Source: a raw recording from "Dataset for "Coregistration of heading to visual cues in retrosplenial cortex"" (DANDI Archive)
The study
Awake mice are head-fixed under a two-photon microscope in a round, air-floated chamber with visual cues on its wall, to ask how retrosplenial cortex relates the sense of heading to visual landmarks. Other recordings use different cues, other ways of changing heading, or incoming axons.

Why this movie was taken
It is one of many recordings, not chosen for what it shows. A motor turns wall and floor around a female mouse (SKKS090); the wall pattern (stars and bars) repeats every 180 degrees. Excitatory neurons express GCaMP6s (Slc17a7-Cre transgenic); brightening reports calcium rises from firing. One grey panel, 1.36 µm per pixel, about 650 µm wide. The clip covers 0 to 59.6 s of the first rotation block, lit according to the protocol: 150 frames, 0.4 s apart, each averaging 4 raw frames (timed at 10 raw frames/s as in the paper; the file states about 20). Heading starts at 330 degrees; full turns are completed at 19.1, 38.4 and 57.9 s. Cue positions were not recorded. Sideways motion was corrected, but focus shifts remain; contrast is fixed, bleaching uncorrected, orientation possibly rotated or mirrored.

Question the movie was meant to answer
Does the activity of individual retrosplenial neurons vary with heading relative to the wall cues as the chamber turns, and if so, how?

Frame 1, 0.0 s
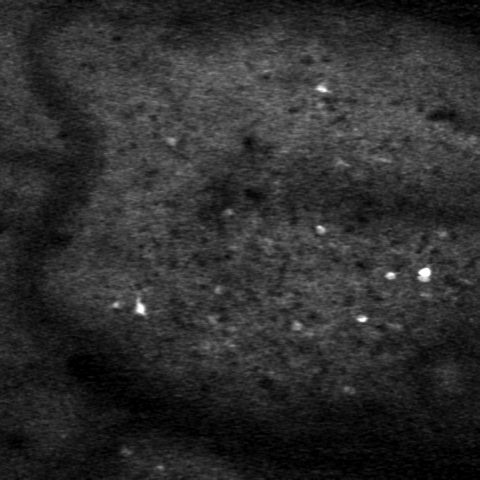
Retrosplenial cortex is thought to tie the sense of heading to landmarks: its excitatory neurons receive visual input as well as head-direction signals from the anterior thalamus and neighbouring areas. Here the mouse's head stays fixed while the wall and floor turn, so heading changes relative to the cues without the vestibular signal of a real head turn. Because the wall pattern repeats every 180 degrees, a neuron driven purely by the view should fire at two opposite headings per turn, whereas one carrying a unique heading should favour one. GCaMP6s in the excitatory cells reports firing as calcium rises, which outlast the spikes by a second or more and so blur tuning.

As rotation begins at 330 degrees, the population looks sparsely active. About half a dozen soma-sized cells stand out strongly, one with a short process that may be a proximal dendrite, and several others are faintly lit; most of the field is diffuse signal, probably neuropil and dim, resting cell bodies. Broad dark bands across the tissue are probably shadows of overlying blood vessels, where activity will be hard to see. One frame cannot separate cells firing now from cells with high resting calcium or strong indicator expression, so heading tuning must be judged from changes that recur across turns.

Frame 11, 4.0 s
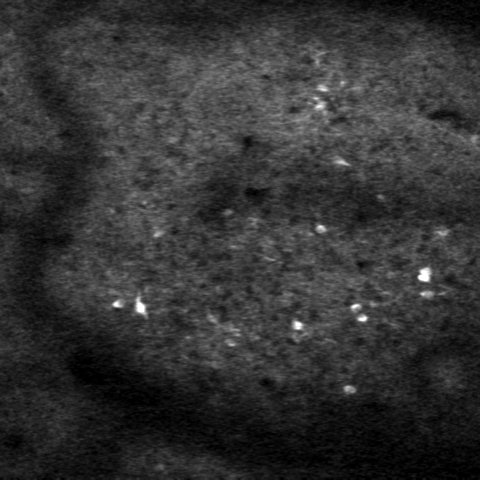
One neuron beside the brightest pair appears to have stopped firing as this part of the turn began. It dims over about 3 s and has merged with the background by 4.0 s, at about the rate expected as calcium is cleared and GCaMP6s releases it. A different cell, next to one already bright in the lower half of the field, lights up from about 3.2 s and probably started firing. By timing, the chamber has turned roughly 75 degrees, so this could be a handover between cells preferring different headings, but a single pass cannot exclude spontaneous bursts or arousal.

Other changes are shared. Several cells brighten by 0.8 s, fade together at 2.0 s and return. At 4.0 s upper cells and processes appear, the neighbour of the lower-left cell with a process more than doubles in brightness, and the neuropil brightens by several percent. The pattern of dark nuclei between the cells does not change, so a shared rise in activity, perhaps with arousal, is more likely than a focus shift. The brightest pair and the cell with a process stay bright throughout, favouring sustained activity or high baseline fluorescence over sharp heading tuning.

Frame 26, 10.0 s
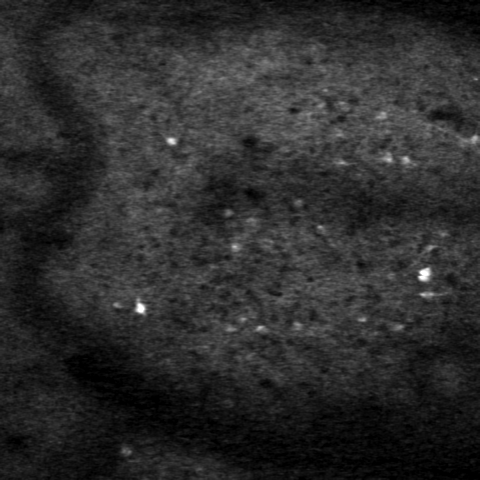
Different neurons become active in turn as the chamber passes from about 75 to 190 degrees of rotation. A cluster in the lower half of the field, with bright processes, lights up by 4.8 s and weakens from about 7 s. Over the same seconds a neighbouring pair fades away, including the cell that started firing at 3.2 s. A neuron in the upper left climbs from about 6 s, peaks near 8.0 s with a process visible, and is fading by 10.0 s. Two adjacent cells in the upper right brighten between 8.4 and 9.2 s, at about 160 to 175 degrees of rotation. Most signals rise within a second or two and decay over seconds, as expected of GCaMP6s after a burst of spikes.

Opposite changes in neighbouring cells favour firing over a simple focus shift. Several cells and the neuropil dim together by 10.0 s, but the dark nuclei between them keep their pattern, so a shared fall in activity is likelier than movement. The sequence could reflect different preferred headings. Since half a turn was completed near 9.5 s, the wall view now begins to repeat, so a view-driven cell should soon fire again.

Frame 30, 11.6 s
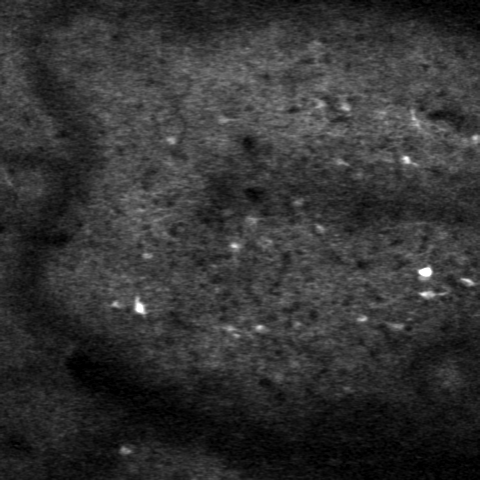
Over about 30 degrees of rotation, a few neurons probably change their firing. The upper-left neuron keeps dimming over the 1.6 s, consistent with slow GCaMP6s decay after its burst near 8 s. Of the two adjacent cells in the upper right, one fades steadily while the other dips, then brightens sharply at 11.6 s with a short process. A cell to the right of the brightest pair goes from barely visible to bright between 10.8 and 11.6 s, fast enough for a new burst. The lower cell of the brightest pair begins to fade from about 10.4 s, so the pair changes shape because one member is probably falling silent.

A process also appears beside a dark vessel and other cells emerge by 11.6 s. The background pattern of dark nuclei barely changes, so these are more likely calcium rises than a large shift of the plane, though a small one cannot be excluded. The wall view now repeats that of roughly 0.5 to 2 s, yet the two cells that brighten most sharply were dark then. For these two, the view alone does not explain the firing.

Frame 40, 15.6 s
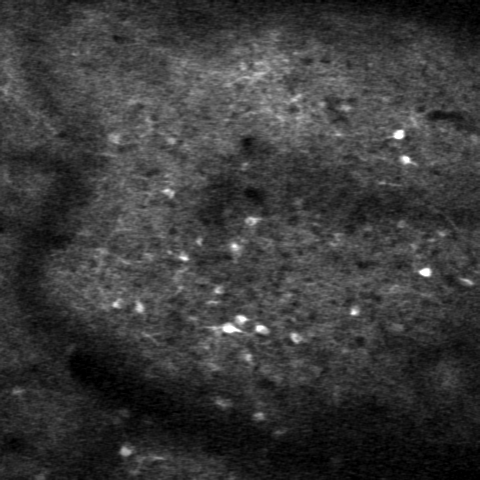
A group of neighbouring neurons in the lower half of the field is probably firing as rotation passes from about 220 to 295 degrees. One cell with processes brightens by 12.8 s, its neighbours by 13.6 s, and all stay bright at 15.6 s. The cell with processes is the one that led the cluster at 4.4 to 4.8 s. It has returned about 8 s later, some 160 degrees of rotation, which gives a hint of view-driven firing. A cell in the upper field flares from 12.0 to 12.8 s and fades over the next 2 s, like a short burst, while one in the upper right emerges at 13.6 s and keeps brightening.

The lower of the brightest pair disappears by about 14.4 s and the lower-left cell with a process dims, so my sustained-activity reading now looks weaker for both. At 15.6 s a central-left cell jumps from invisible to bright, and many other cells and the neuropil brighten within 0.4 s. Vessel shadows and dark nuclei keep their pattern, so this looks like a shared rise in activity, perhaps with arousal, which limits any claim of tuning.

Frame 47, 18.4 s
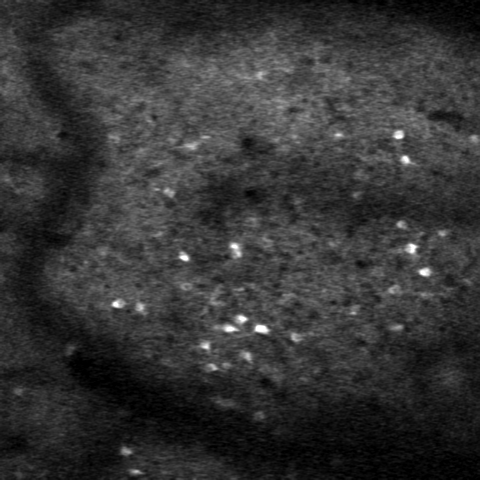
A new set of retrosplenial neurons probably fires as the chamber nears the end of its first turn, from about 295 to 347 degrees of rotation. Their rises are staggered: the central-left cell that appeared at 15.6 s strengthens by 16.0 s with one near the right-hand bright cell, one just below the active cluster follows by 16.4 s, then one in the lower left by 16.8 s. About two dozen cells are bright at that point, the most so far. The new cells stay bright to 18.4 s, longer than one GCaMP6s decay after a brief burst would suggest, so spiking probably continues.

The cluster also stays bright, its cell with processes dimming only slightly. That cell has now been active over about 100 degrees of rotation, and it does not repeat the fading seen half a turn earlier near 7 s, so the hint of view-driven firing is not strengthened. The upper neuropil and several small cells dim by 17.6 to 18.4 s while the background nuclei keep their pattern, pointing to a shared fall in activity or arousal. The next turn must show whether these onsets recur.

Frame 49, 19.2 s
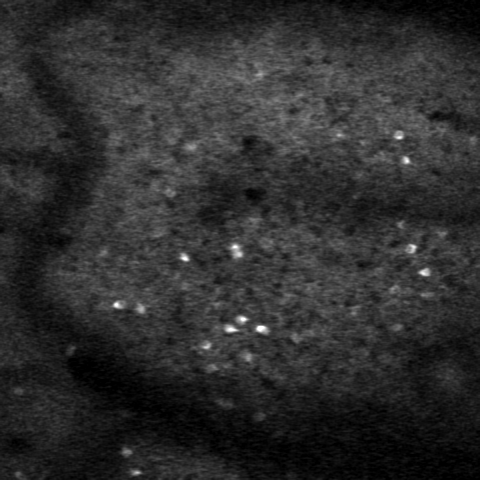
The chamber completes its first turn at about 19.1 s as activity across the field weakens. Within 0.8 s the upper-right pair, several right-hand cells, the dimmer cells below the cluster and the upper neuropil all fade, and fine processes are lost. The bright cells have lost about a quarter of their signal since 18.0 s, a pace compatible with GCaMP6s decay. The dark nuclei in the background keep their pattern, so a shared fall in firing, perhaps with arousal, is likelier than a focus shift.

One neuron goes the other way. The lower cell of the central pair, dim until about 17.6 s, is bright by 18.8 s and holds, so it has probably started firing beside its active neighbour. The central-left cell, the left-hand neurons and the three-cell cluster stay bright, so their calcium probably remains high. About a dozen cells are now bright, against half a dozen at the same heading at the start. Calcium left from earlier firing and arousal could both contribute, so heading alone does not explain the pattern.

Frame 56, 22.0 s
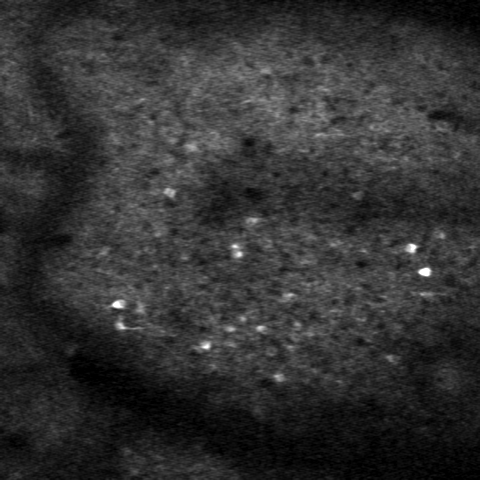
As the second turn covers its first 55 degrees or so, one group of neurons falls silent while another probably fires. The three-cell cluster, the central-left cell and the upper-right pair fade over 1 to 3 s, about as fast as calcium and GCaMP6s signals decay after spiking stops. Meanwhile a lower-left cell with a long, thin process, dark until now, lights up between 19.2 and 20.0 s. It, the cell above it and the two right-hand cells are bright by 20.8 s and stay so, suggesting renewed or sustained firing.

Little of this repeats the first turn. The long-process cell was not active before, and lies just below the cell with the short process that was among the brightest over these headings from 0.0 to 3 s. That cell stays dim through 22.0 s. The right-hand cell that faded over the first 4 s is barely visible. The first pass through these headings therefore does not predict the second for these cells, which weakens a simple heading account. The background pattern of dark nuclei is steady, so focus movement is unlikely to hide a repeat.

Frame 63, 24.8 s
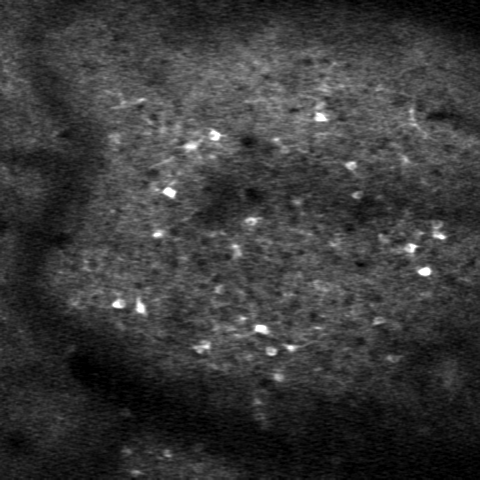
Many retrosplenial neurons brighten as the chamber covers about 55 to 105 degrees of its second turn. The first clear onset is the cell with the short process, beside the upper lower-left cell, which jumps by 22.4 s and stays bright while most of the field is steady. A lower-right cell that was bright for the first 5 s of the movie flares briefly at the same moment. The lower-left cell with the long process holds to about 22.8 s, then fades.

At 23.6 s several cells rise together within 0.4 s: one in the upper field, one left of the upper dark spot, the left-centre cell and the bright cell above it. By 24.8 s more cells, fine processes and cells beyond the lower vessel emerge. The background nuclei keep their pattern, so this is probably a shared burst of firing, perhaps with arousal, rather than a focus shift. The right-hand cell of the lower cluster also returns near the heading where it lit up in the first turn, but its left neighbour with processes does not. The left-centre cell had brightened more weakly at similar headings, at 4.0 to 4.8 s, a tentative hint of heading-linked firing.

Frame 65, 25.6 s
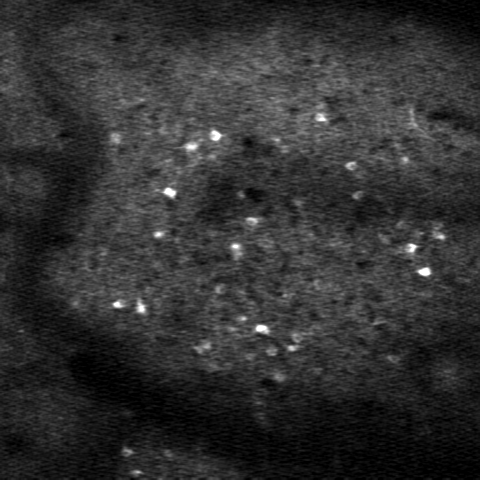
The broad brightening at 24.8 s largely reverses within 0.8 s, as the chamber turns from about 106 to 121 degrees. The neuropil loses about 15 percent across the whole field, fine processes at upper left and in the lower cluster fade, and several cells there and on the right weaken. Most of the brightest neurons lose much less. The pattern of dark nuclei is unchanged, so a shift of focus is not supported; the neuropil may be following a brief shared burst or a fall in arousal. Losing the whole rise this quickly is faster than GCaMP6s usually allows, so a fluctuation in light or a brief movement within the frame cannot be excluded.

One neuron goes the other way: the upper of the two central cells brightens by 25.2 s and stays bright, probably from new firing. A faint cell beside a dark spot appears at 25.2 s, and a ring-like cell emerges in the lower cluster by 25.6 s. Its dark centre is expected, because the indicator is largely kept out of the nucleus, so it may also be starting to fire.

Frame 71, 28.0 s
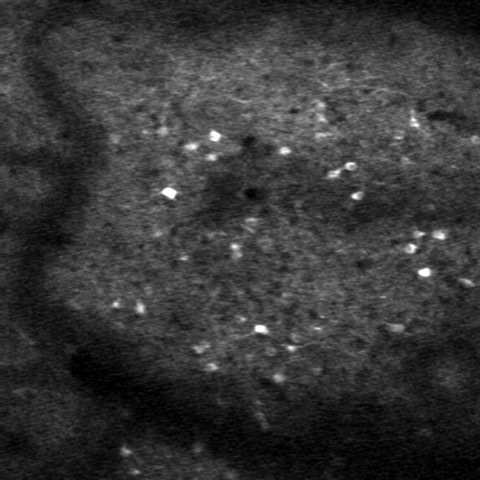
Several retrosplenial neurons probably fire in turn as the chamber passes from about 121 to 166 degrees of its second turn. A cell just right of the upper dark spot climbs from faint at 26.0 s to bright by 26.8 s and holds, and a cell to its lower right, in the shaded tissue, brightens from 26.4 to 27.2 s. The surrounding texture changes little then, favouring calcium rises over focus movement. Meanwhile the left-centre cell and the lower-left pair fade over 1 to 2 s, consistent with GCaMP6s decay after firing slows.

An upper-left cell with a process appears at 26.0 s and is clearer by 26.8 s. It lies roughly one cell diameter from the neuron that peaked near 8.0 s at a similar heading, and that neuron itself stays dark. This is therefore a neighbour firing, not one cell returning to its heading.

From 27.6 s, fine upper processes and several cells emerge together, including one beside the vessel, while a bright right-hand cell starts to dim and the pattern of background nuclei alters across the field. The plane is probably shifting, so these late onsets are less secure.

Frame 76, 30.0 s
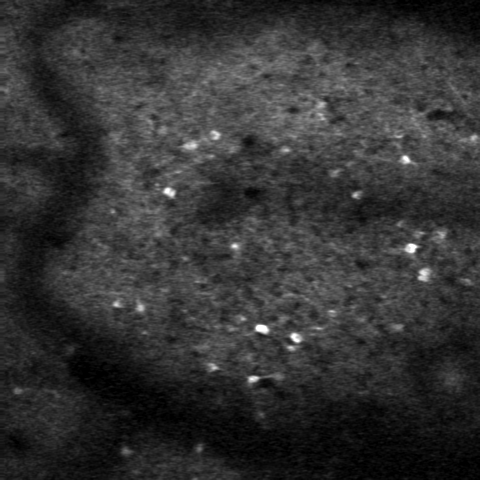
A brief shift of the imaging plane, peaking at 28.4 to 28.8 s and over by about 29.6 s, hides part of the activity as the chamber turns from about 166 to 203 degrees and passes its half-turn. Several cells on the right, in the lower field and beside the upper-right vessel appear and fade with it, while a bright right-hand neuron drops to half and returns to its earlier level by 29.6 s, so neither change shows firing.

Other changes outlast the shift. A lower-field cell just right of the bright cluster cell is far brighter by 29.2 to 29.6 s than before it. An upper-right cell with short processes goes from faint to bright by 29.6 s. It is the neuron that came on at 8.8 to 9.2 s, so it has recurred some 20 to 30 degrees later in the turn, tentative support for heading-linked firing. A cell with a process beside the lower vessel jumps at 30.0 s, once the plane has returned, and probably fired. The lower cell of the right-hand brightest pair is visible again from 28.4 s, as the upper one dims.

Of an adjacent pair nearer the midline of the shaded band, the upper cell fades first and is lost, so it has probably stopped firing.

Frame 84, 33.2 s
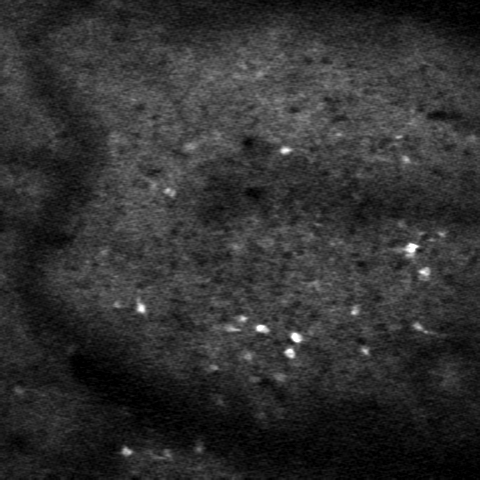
A few neurons in the lower field probably fire as others fall silent, while the chamber turns from about 203 to 263 degrees of its second turn. The cell just right of the lower cluster's brightest cell jumps again between 31.2 and 31.6 s, and the cell beneath it brightens through 32.8 s; both stay bright. The first also rose at 12.8 to 13.6 s, about one turn earlier, tentative support for heading-linked firing, though it had already fired near 29.2 s. The second has no clear earlier burst.

The cell right of the upper dark spot flares between 32.0 and 32.8 s. It also brightened near 26.4 s, so its two onsets lie about 110 degrees apart, matching neither a half nor a full turn.

The left-centre cell, the upper-left pair and the cell in shaded tissue fade over 1 to 3 s, consistent with GCaMP6s decay. Several lower-right cells, one with a process, and cells beyond the lower vessel rise almost together near 32.0 s. The background nuclei are steady, so these neurons probably share a burst rather than drift into focus. The cell beside the vessel that jumped at 30.0 s decays with a time constant of about 2 s and is faint by 33.2 s, as expected after a short burst.

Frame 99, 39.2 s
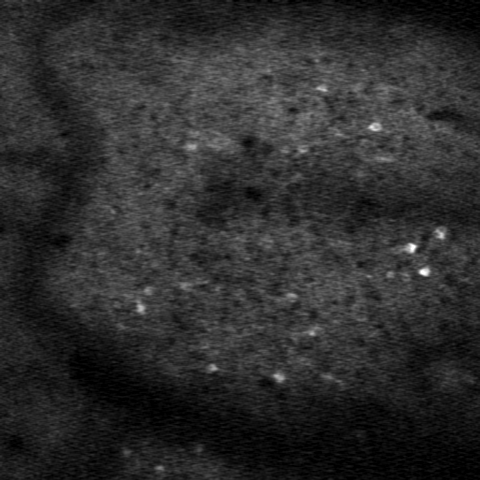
Retrosplenial neurons probably hand over firing as the chamber turns from about 263 degrees to the end of its second turn and some 15 degrees into the third. The lower cluster fades from about 33.6 s and is nearly lost by 37.2 s, at a rate consistent with GCaMP6s decay, while its right-hand neighbour brightens from 35.2 s, then weakens. The far-right cell climbs from 34.4 s, peaks near 36.0 s and declines; the one below it brightens early and stays bright. An upper-right cell climbs gradually to 38.8 s, its dark centre reflecting a nucleus with little indicator.

One cell below the cluster brightens at 36.0 s, about a turn after it came on near 16.4 s, tentative support for heading-linked firing. The central-left cell that brightens by 37.2 s lies about 40 µm from the one of 16.0 s, so it is not a recurrence. The cluster does not repeat either: in the first turn it stayed bright past 19 s. The cell left of the right-hand bright neuron, bright at 0.0 s, returns from 37.2 s near the same heading, but was barely visible one turn earlier.

The neuropil has been low and steady since about 34.4 s, so little of this reflects a shared change at the turn's end. The regular streaks at 39.2 s also cross the vessel shadow and are probably electrical, not movement.

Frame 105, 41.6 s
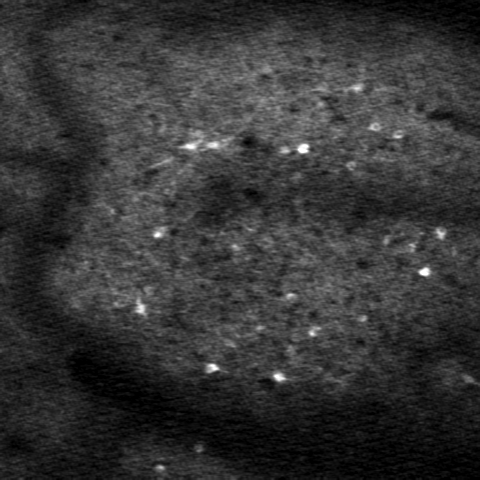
A few retrosplenial neurons probably begin firing as the chamber covers about 15 to 59 degrees of its third turn. Right of the upper dark spot, a cell climbs from faint to bright between 40.4 and 40.8 s and stays bright to 41.6 s, as expected of GCaMP6s during continued spiking. It is the right-hand neighbour of the cell that came on near 26.4 and 32.0 s, which is only faint now, so its onset says nothing about that cell's tuning.

Left of that spot, two cells brighten, one showing a process from 40.4 s. At 41.6 s the left-centre cell strengthens sharply, the lower-left cell brightens with its short process, and the neuropil rises by nearly a tenth across the field. Another long process emerges then, with the background nuclei steady, so a shared rise in activity is likelier than a focus shift. The left-centre cell has now brightened between about 55 and 95 degrees in all three turns, the best hint of heading-linked firing so far. The lower-right cell of 0 to 5 s and 22.4 s also brightens weakly again.

One right-hand cell fades by more than half between 39.6 and 41.6 s, consistent with GCaMP6s decay after firing stops, while its lower neighbour stays bright.

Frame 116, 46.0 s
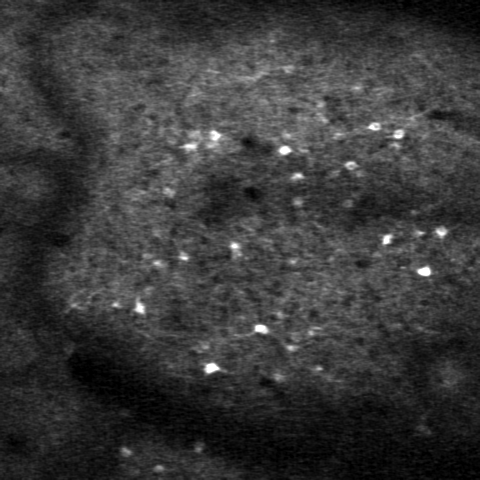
Two neighbouring retrosplenial neurons probably hand over firing as the chamber turns from about 59 to 140 degrees of its third turn. Right of the upper dark spot, one cell fades over about 3 s, consistent with GCaMP6s decay, while the cell just left of it brightens by 43.2 s and stays bright. The latter also came on near 26.4 and 32.0 s, so its onsets still share neither one heading nor a half-turn spacing.

A central cell jumps by 42.4 s and holds, a cell in the shaded tissue climbs steadily, and the right-hand cell of the lower cluster brightens from 44.0 to 46.0 s. The shaded cell lies about 80 µm from the one that rose near 26.4 s, so it is a different neuron and not a recurrence.

Left of the spot, more active cells show the dark centre expected where GCaMP6s is kept out of the nucleus. At 46.0 s fine upper processes emerge, the neuropil rises by about a tenth, and the central-left cell of 15.6 s jumps at a heading about 150 degrees from its first-turn onset. The upper-right pair and a right-hand cell brighten over the same second. The background nuclei change little, so this is probably another shared burst, perhaps with arousal.

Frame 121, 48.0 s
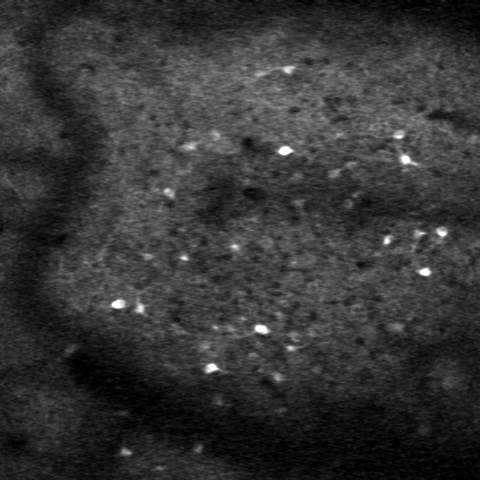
At least two retrosplenial neurons probably start firing as the chamber turns from about 140 to 177 degrees of its third turn. In the lower left, a faint cell becomes one of the brightest in the field between 47.2 and 47.6 s and stays so, while its neighbour dims slightly. In the upper right, a cell with short processes climbs from faint at 47.2 s to bright at 48.0 s.

The upper-right cell is the one that came on near 29.6 s and, in the first turn, at 8.8 to 9.2 s. It has now begun firing at about 165 to 200 degrees in all three turns, tentative support for heading-linked firing. The lower-left pair faded over similar headings in the second turn, so that onset does not obviously repeat.

The upper-right pair's upper cell, the shaded-tissue cell and the two cells left of the upper dark spot fade over 1 to 2 s, consistent with GCaMP6s decay. A small, brief focus shift near 46.8 to 47.2 s is likely: several cells seen only with the larger shift near 28.8 s flicker on again, and two right-hand cells dip. Both main onsets outlast it and exceed the earlier levels of the same cells, so they stand.

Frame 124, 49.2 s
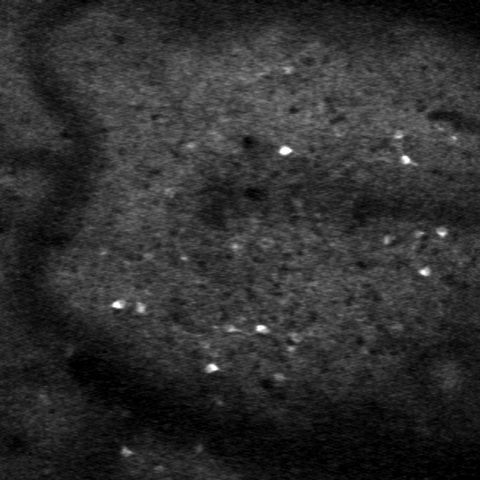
Just after the chamber passes its half-turn (about 177 to 199 degrees of the third turn), many retrosplenial neurons fade together. The left-centre cell, the two cells left of the upper dark spot, the uppermost cell with its process and several right-hand cells all weaken over 1.2 s, losing about a quarter of their signal, while the neuropil falls by about a tenth. That pace is compatible with GCaMP6s decay, and the background nuclei hold their pattern, so a shared fall in activity, perhaps with arousal, is likelier than focus movement.

Only one cell moves clearly the other way. In the lower cluster the left cell, with its thin processes, brightens gradually and may be starting to fire.

The neuron right of the upper dark spot stays very bright, as it has since about 43.2 s. It spans over 100 degrees of rotation, so its firing is sustained or broadly tuned. The main lower-left and lower-field cells also hold. A comparable shared fade came by 10.0 s, near this heading in the first turn, but others came at quite different headings, so it need not reflect tuning.

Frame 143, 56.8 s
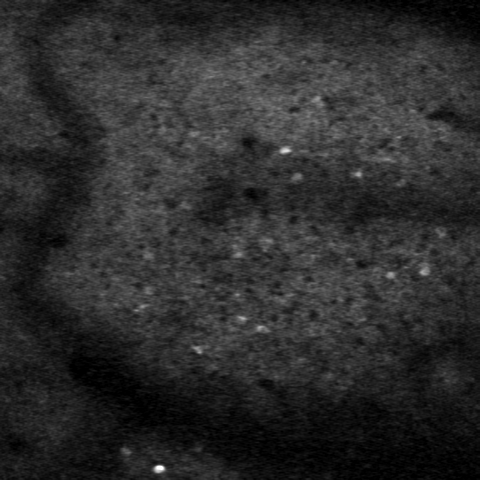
A neuron beyond the lower vessel probably fires strongly while other retrosplenial cells fall silent, as the chamber turns from about 199 to 340 degrees of its third turn. That neuron climbs from faint at 49.2 s to among the brightest in the field by 54.4 s and holds, while a cell close by stays dimmer. The lower-left pair, a lower-field cell and the upper-right cell with short processes fade over 2 to 5 s, consistent with GCaMP6s decay.

Other neurons take their turn. In the lower cluster, the right cell fades first, the left cell brightens by 51.6 s, then a neighbour by 54.4 s. A cell at left centre, one left of the upper dark spot and one in the shaded tissue all rise by 52.4 s. From 56.0 s the cell left of the right-hand bright neuron returns, near the heading where it came back in the second turn. The neuron right of the upper dark spot remains bright across some 250 degrees, arguing against narrow heading tuning.

A ring-like right-hand cell appears near 52.8 s. Background nuclei are steady, so it is probably an active neuron with an unlabelled nucleus. Cells and neuropil dim modestly by 56.8 s, perhaps with falling arousal.

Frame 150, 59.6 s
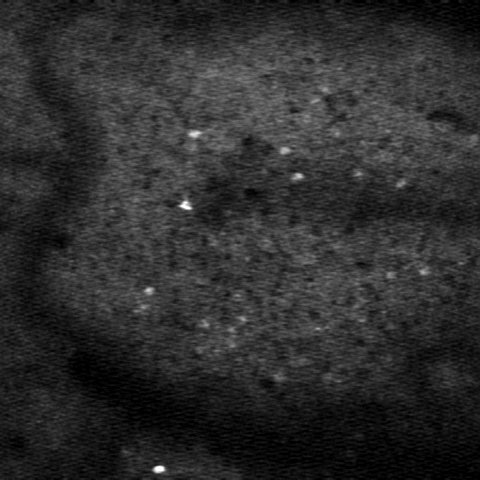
Several retrosplenial neurons probably fire more strongly together as the chamber turns from about 340 degrees of its third turn to 31 degrees of its fourth. The left-centre cell climbs from faint at 57.2 s to among the brightest by 58.8 s, the cell left of the upper dark spot brightens from 57.2 s, and the shaded-tissue cell rises by 57.6 s. All three hold, as GCaMP6s would during continued spiking, and all three had already risen once near 52 s, over 100 degrees earlier in the turn.

The left-centre cell is a different neuron from the one of 41.6 s, and no burst of it was seen in the first two turns, so it gives no evidence of recurrence. The shaded-tissue cell also fired near 45 s, at a very different heading.

The neuron right of the upper dark spot dims but persists, the one beyond the lower vessel stays bright, and the lower cluster fades. In the lower left, the cell with the short process peaks weakly near 57.6 s and declines as a cell above it brightens. Background nuclei change little, so focus is unlikely to explain these changes. Three turns show changing activity but establish no cell's tuning.

